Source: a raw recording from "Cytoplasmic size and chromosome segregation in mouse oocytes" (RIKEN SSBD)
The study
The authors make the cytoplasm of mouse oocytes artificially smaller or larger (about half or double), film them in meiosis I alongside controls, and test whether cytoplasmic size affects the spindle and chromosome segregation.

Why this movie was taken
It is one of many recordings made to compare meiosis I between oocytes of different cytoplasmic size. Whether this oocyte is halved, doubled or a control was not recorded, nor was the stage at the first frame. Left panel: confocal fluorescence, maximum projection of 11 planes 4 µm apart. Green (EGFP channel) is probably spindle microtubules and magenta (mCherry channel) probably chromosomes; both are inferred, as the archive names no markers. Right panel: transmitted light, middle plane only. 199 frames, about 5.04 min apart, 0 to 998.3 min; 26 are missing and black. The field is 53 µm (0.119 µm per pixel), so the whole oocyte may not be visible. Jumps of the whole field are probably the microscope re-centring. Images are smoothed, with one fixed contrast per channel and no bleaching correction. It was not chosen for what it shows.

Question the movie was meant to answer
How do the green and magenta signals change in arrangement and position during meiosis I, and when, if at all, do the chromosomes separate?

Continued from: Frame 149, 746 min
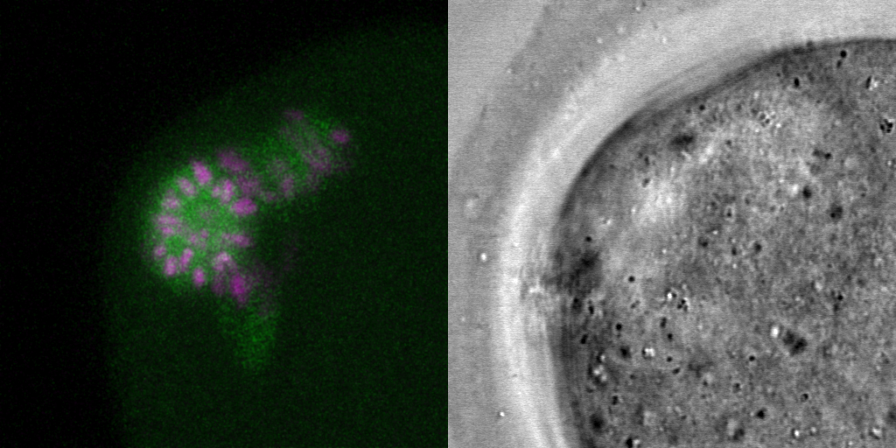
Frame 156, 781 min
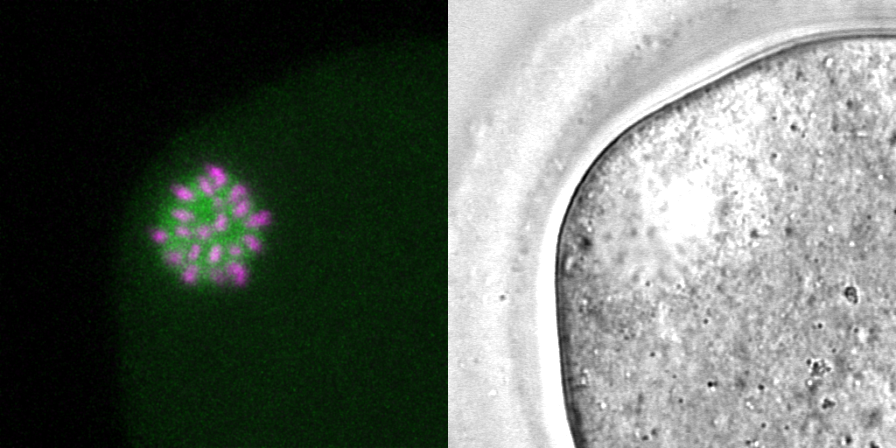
The oocyte now has one well-organised set of about 20 dyads, probably approaching metaphase II. At 746 min most lay in a ring, but from about 756 min more occupy the middle, and by 781 min they fill a disc about 14 µm wide, with presumed microtubules between them. Dyads congressing onto a plate viewed end-on would explain this, although slight tilting could contribute.

The other set fades in stages: its microtubule tail by 756 min, then its chromosome-bearing arm shrinks toward the disc and is gone by 781 min. The disc gains no comparable number of chromosomes, so merging is unlikely. The polar body has more likely moved out of the imaged depth, since the oocyte edge sharpens as focus shifts.

By 781 min dark spots matching the disc lie in organelle-poor cytoplasm at the middle plane, about 5 µm from the cortex. This settles my earlier doubt: the rosette is probably the oocyte's set. Sister chromatids show no separation, and abscission remains unproven.

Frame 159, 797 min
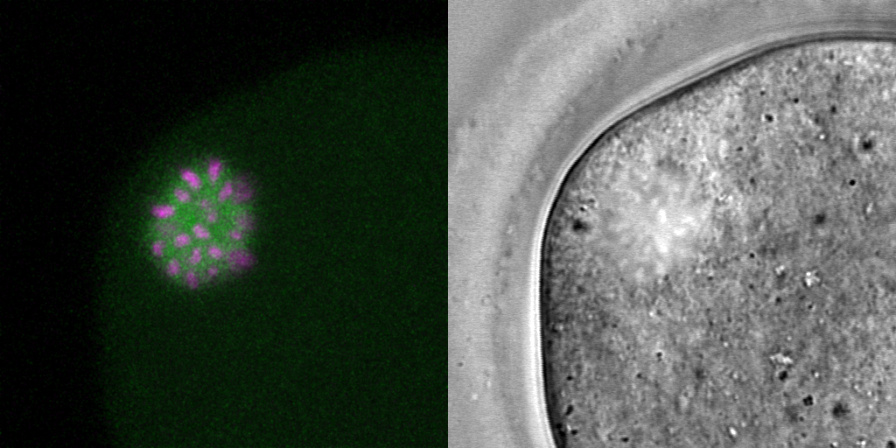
The oocyte keeps about 20 separate dyads spread over a disc with presumed microtubules throughout, so it is still in prometaphase or metaphase II with no visible sister separation. The number of bodies does not obviously rise and no second set appears, though separation along the viewing axis would be partly hidden.

The disc changes from nearly round, about 14 µm across, to slightly oval by 797 min, about 13 by 16 µm. Two bodies on its interior side become dim and blurred, while those facing the cortex stay sharp. A spindle tilting slightly from end-on could explain both, with that side sinking away from the sampled planes. Small shifts among neighbouring dyads also fit motors and dynamic kinetochore attachments still adjusting the plate.

The chromosomes turn from dark to bright in transmitted light, showing a focus shift, so the one-micrometre widening of the gap to the cortex is not convincing movement. In other mouse oocytes, Emi2 restrains APC/C and holds metaphase II until fertilisation; this stable arrangement is compatible with approaching that arrest.

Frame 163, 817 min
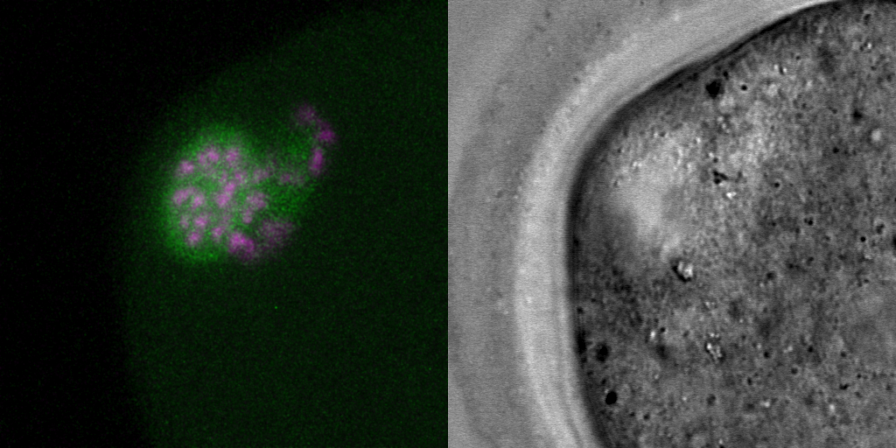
The second chromosome set probably returns to the imaged volume, while the oocyte's own dyads stay together without visible sister separation. The disc still holds roughly 18–20 short bodies within about 12 µm. At 812 min only a dim trace appears on its interior side; by 817 min several chromosomes form a curved chain about 15 µm from the disc centre, with presumed microtubules and fainter bodies between.

Because the disc loses no comparable number, anaphase II or wholesale escape of dyads is unlikely, though a few intervening bodies could be unaligned dyads. The oocyte edge blurs as the middle plane changes, so depth explains this return as it did the earlier disappearance. The set probably belongs to the polar body, lying above or below the oocyte's spindle.

Presumed microtubules also broaden into a halo beyond the disc, mainly toward the cortex. This may be spindle sampled nearer a pole, or tilting, rather than new growth. Abscission remains unproven.

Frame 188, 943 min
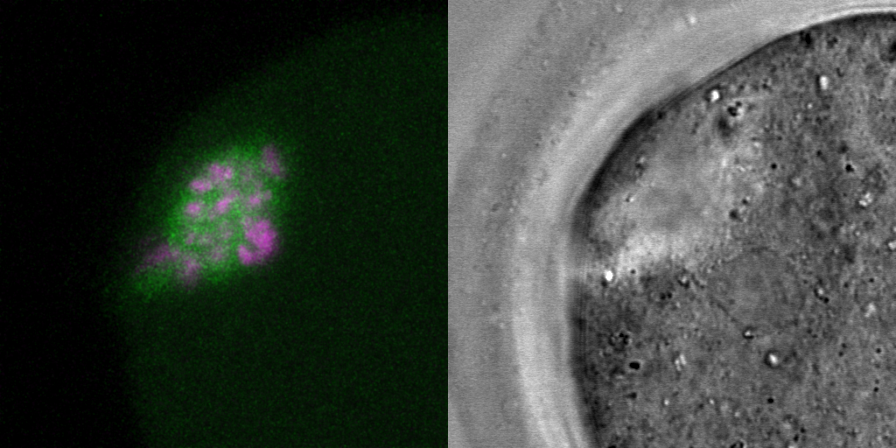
The oocyte is holding an aligned meiosis II plate, most likely metaphase II arrest seen nearly end-on. At 837 min about 20 short dyads form a regular rosette some 12 µm across with presumed microtubules throughout. No second set is visible then, so the intervening bodies at 817 min were probably not unaligned oocyte dyads. The rosette stays recognisable through 877 min, with no sister separation evident. Emi2 restraint of APC/C, known from other mouse oocytes (PMC11811201), would explain this persistence.

The second set reappears on the interior side by 857–877 min. From 903 min a compact cluster remains there, while blurred chromosomes and a microtubule tail extend toward the cortex. These probably belong to a polar body rolling above or below the spindle. In transmitted light a curved outline ending at a cortical notch crosses the rosette's position at 872 min and again from about 900 min, and is probably that polar body's edge.

Until 857 min the rosette's chromosomes were also visible in a middle plane that cut a sharp oocyte edge, which supports their lying in the oocyte. By 943 min part of the oocyte's disc is dim and fewer dyads are distinct. Tilt, depth and overlap can explain this, but the sets are now hard to separate and abscission remains unproven.

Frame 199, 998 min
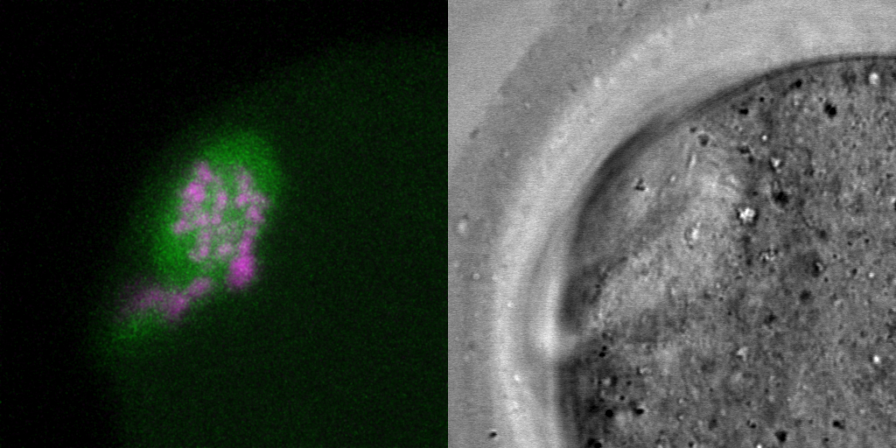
The oocyte ends the recording with its homologue sets condensed and no visible sister separation, compatible with meiosis II arrest in the well-ordered set. About 20 short bodies persist in a rosette roughly 11–14 µm across, many keeping their neighbours, which fits dyads held by dynamic kinetochore attachments. The distinct dyads seen from 963 min suggest that the dimming at 943 min was depth or tilt.

The presumed microtubules form a smooth oval around the rosette throughout this interval. Between 978 and 998 min the oval shows farther beyond the rosette, mostly on the side away from the cortical arm, while its total area grows only by about a tenth and its brightness hardly changes. A spindle tilting so that one half projects beside its plate is likelier than rapid assembly; labelled cytoplasm in an overlying polar body could add to it. The cortical chromosome arm also separates more clearly from the rosette, while the compact cluster remains alongside.

The curved outline and cortical notch, probably the polar body's edge, still cross the rosette's position at 968 min. Overlap in projection does not place the rosette inside the polar body, so it most likely remains the oocyte's set, with the arm and cluster belonging to the polar body. Abscission remains unproven.

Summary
The oocyte left prophase arrest when its nucleus and nucleoli disappeared between 15 and 25 min. Presumed microtubules then grew around the condensing bivalents, forming a transient wedge (71 min) and then a ball (86–106 min). For several hours the bivalents covered an array as wide as the microtubules. From about 250 min the array slowly narrowed from about 18 to 15 µm and lengthened from 19 to 21–23 µm, while the chromosome field shrank from about 20 to 12 µm. From about 460 min microtubules extended well beyond both sides of the bivalents, so bipolarity became convincing. Faster changes in outline were probably the spindle rocking. Its centre meanwhile came about 6 µm closer to the cortex.

Homologue sets were first seen apart at 605 min, presumably after APC/C and separase activation. They reached about 27 µm apart by 635 min, with microtubules concentrated between them from 615 min. Two cortical bulges formed; one was probably resorbed as the spindle turned to cross the cortex by 645 min. The midzone narrowed to a knot by 681–686 min.

Without visible nuclear reformation, both sets stayed condensed with microtubules. A rosette of about 20 probable dyads, most likely the oocyte's, persisted to 998 min without visible sister separation, compatible with metaphase II arrest.

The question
Partly answered. The movie shows the timing of homologue separation clearly: one spread group at 600 min, two sets at 605 min and wide separation by 615 min, about 9.7 hours after envelope breakdown. Microtubule signal goes from diffuse (0 min) to wedge, ball and bipolar spindle (71–600 min), then midzone (615–645 min).

The bivalents gathered toward the spindle's middle, occupying its full length near 200 min but only about half of it after 460 min. A tight metaphase I plate was never proven, because the projection hides depth. The array began near the cortex and approached it gradually, its centre going from about 17 to 10–11 µm away between 2 and 10 hours; migration along the viewing axis would be hidden. Segregation accuracy cannot be counted. One oocyte of unrecorded size cannot test the effect of cytoplasmic volume.

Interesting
1. Two bulges at 605–625 min, one containing one set and the other beside the second, suggest that both sets triggered cortical protrusion because the spindle lay along the cortex. This resembles mouse anaphase II, where paired bulges form and one collapses as the spindle rotates (PMC8448345). I am confident of the bulges and fairly confident of the loss of one by 635 min, but less so of the cause. Imaging actin, myosin and active Cdc42 in three dimensions, then perturbing Cdc42, would test it.

2. A ring about 4 µm wide can be followed from about 86 min to at least 454 min, through much bivalent rearrangement. It could be a ring bivalent with two crossovers or several chromosomes stuck together, which might misattach. Confidence is moderate to high that it was one unit, low on its identity. Kinetochore labelling with fine z-sections would distinguish these.

3. The second set kept condensed chromosomes and microtubules after cytokinesis. The polar body may also attempt a meiosis II spindle, perhaps sharing CDK1 activity while still connected to the oocyte. Another oocyte in the same dataset, with its polar body clearly in view, also keeps condensed chromosomes among microtubules there for hours. Confidence is moderate for the observation and low for the cause. A membrane marker, a CDK1 reporter and photobleaching across the bridge would test it.

